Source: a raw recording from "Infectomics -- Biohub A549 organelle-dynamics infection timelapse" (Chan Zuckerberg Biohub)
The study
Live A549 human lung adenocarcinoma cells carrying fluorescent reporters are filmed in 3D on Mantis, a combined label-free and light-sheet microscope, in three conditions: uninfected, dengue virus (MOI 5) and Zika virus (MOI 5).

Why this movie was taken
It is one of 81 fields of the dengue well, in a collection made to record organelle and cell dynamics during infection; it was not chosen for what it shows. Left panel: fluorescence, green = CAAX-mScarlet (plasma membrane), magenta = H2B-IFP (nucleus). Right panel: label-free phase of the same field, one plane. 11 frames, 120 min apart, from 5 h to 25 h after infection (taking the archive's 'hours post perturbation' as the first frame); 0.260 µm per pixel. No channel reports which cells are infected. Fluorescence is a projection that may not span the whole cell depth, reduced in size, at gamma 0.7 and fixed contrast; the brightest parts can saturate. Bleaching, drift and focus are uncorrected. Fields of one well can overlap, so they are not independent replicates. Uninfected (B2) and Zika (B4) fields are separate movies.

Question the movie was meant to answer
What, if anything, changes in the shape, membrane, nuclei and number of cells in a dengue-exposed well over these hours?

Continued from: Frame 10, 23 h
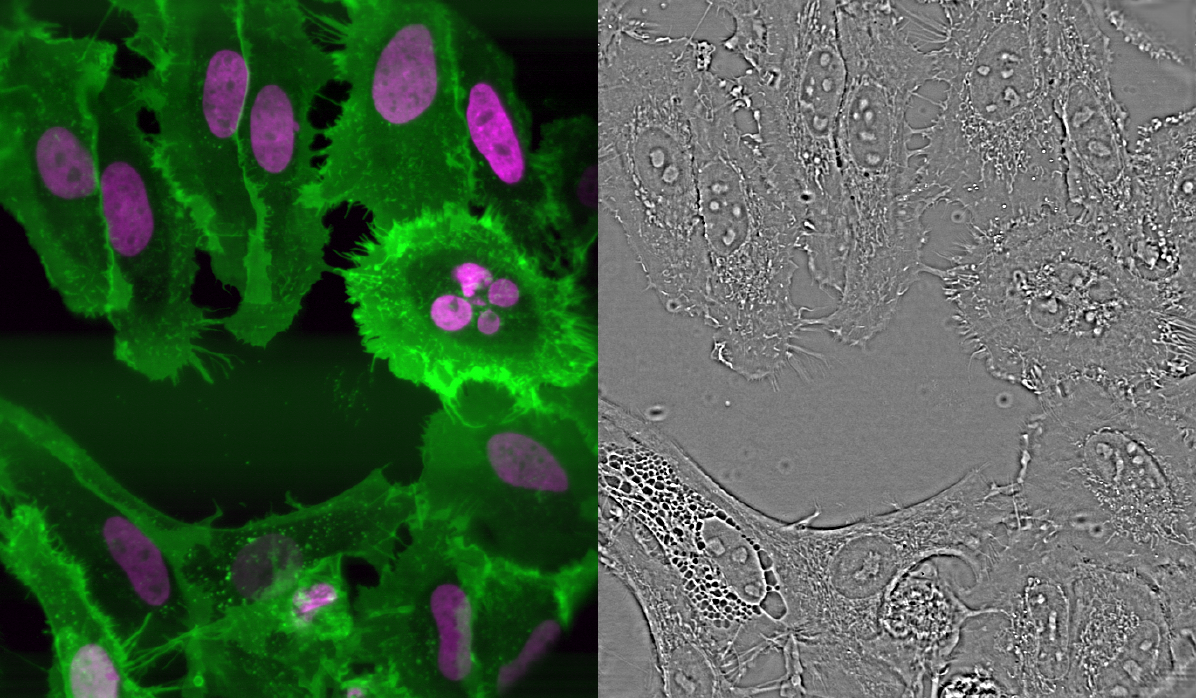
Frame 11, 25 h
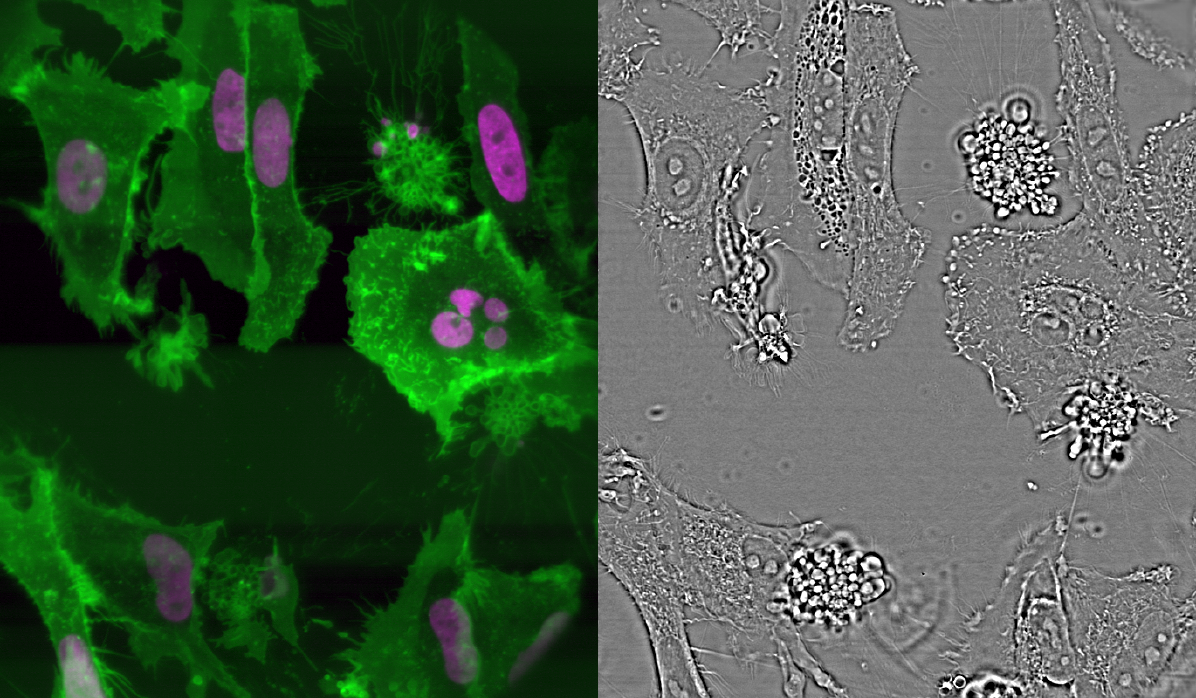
Several cells have died within two hours, most likely by apoptosis, so death is now the main change in this field. The broad cell at top has collapsed into CAAX-lined blebs with small H2B-positive fragments, leaving retraction fibres where it was spread. Blebbed remains also replace the lower sister and the thin cell just below the multi-lobed one, whereas the lower-right cell with the once-bent nucleus survives. A fourth body lies where the puncta-rich cell was, beside chromatin as dim as that cell's nucleus, so it is probably that cell. The rounded cell is no longer recognisable and its bright chromatin is gone; it may have died and lifted off. In other work, caspase-cleaved ROCK1 drives such blebbing (PMC8087448).

The lower-left cell has lost almost all its vacuoles and stays spread, so vacuolation need not be lethal. Foam now fills the upper sister, while its neighbour across their long border is clear. The cells that died were not foamy at 23 h, though vacuoles could have formed unseen between frames. The multi-lobed cell survives, its chromatin bodies smooth and its margin respread.

Three uninfected fields at this hour show neither foam nor clustered collapse, while another field of the dengue well shows foam and blebbed bodies. That favours infection over imaging light alone, but these cells' own infection remains unknown.

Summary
A549 cells crawl by extending actin-based lamellae and pulling in their rear, and they divide and make loose, changeable epithelial contacts. Dengue would be expected to replicate on ER membranes during these hours, but no reporter shows which cells carry virus. From 5 to 9 h, cells migrated and left CAAX-positive fibres and tracks. One large cell rounded up at 9 h and respread by 11-13 h as two H2B-positive daughters; an earlier division at lower left, by 7 h, is likely. From 13 to 21 h, neighbours spread into the open ground, sealing gaps and reopening others. At 21 h a bottom cell rounded; it was no longer recognisable at 25 h, without a confirmed outcome. At 23 h a spread cell filled with vacuoles, and by 25 h it had largely recovered while the upper of the two daughters had become foamy. Between 23 and 25 h about four cells, including the lower daughter and probably the puncta-rich cell, collapsed into blebbed bodies, one with clear H2B fragments, consistent with apoptosis. Other neighbours stayed spread.

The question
The movie answers partly: it shows what changed, but not whether dengue caused it. Shape and contacts changed throughout, as in ordinary migration (5-21 h). Most surviving nuclei stayed smooth, and the abnormal ones were present early. Visible nuclei rose from about ten at 5 h to about fifteen at 21 h through division and probable immigration, then fell to about nine intact ones at 25 h, though cells also cross the field edge. Vacuolation (23-25 h) and clustered blebbing death (25 h) are the main late changes. Three uninfected fields showed migration, division and scattered debris but neither of these from 19 to 25 h. Of two other dengue fields, one had foamy cells at 25 h and blebbed bodies from 21 h, while the other had no foam and only refractile bodies at its edges. This favours an infection effect over imaging light alone, but it is one well per condition, the uninfected fields were denser, and no infection marker links the damaged cells to virus.

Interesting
1. Vacuolation came and went between 21 and 25 h in one spread cell, then appeared in the upper daughter as her sister died. The dying cells were not visibly foamy at 23 h, though a brief episode between frames could be missed. It may be reversible ER or endosomal swelling, separate from death. The vacuoles are clear, their origin is not. Test with ER and LAMP1 reporters, viral NS3 staining and faster imaging.

2. The multi-lobed cell had its nuclear defect at 5 h, when its lobed nucleus already stood at the right edge. It migrated and survived to 25 h as neighbours died. Stable micronucleation is likely, resistance to death speculative. Test with lamin and cGAS staining, and compare survival of such cells across wells.

3. Membrane dots left on bare substrate near the centre persisted from 5 to 25 h. They could be migrasomes, which form on retraction fibres of migrating cells (PMC9786993), or fibre remnants; persistence is clear, identity is not. Test with tetraspanin-4 labelling, and with dengue envelope staining to see whether they carry virus.

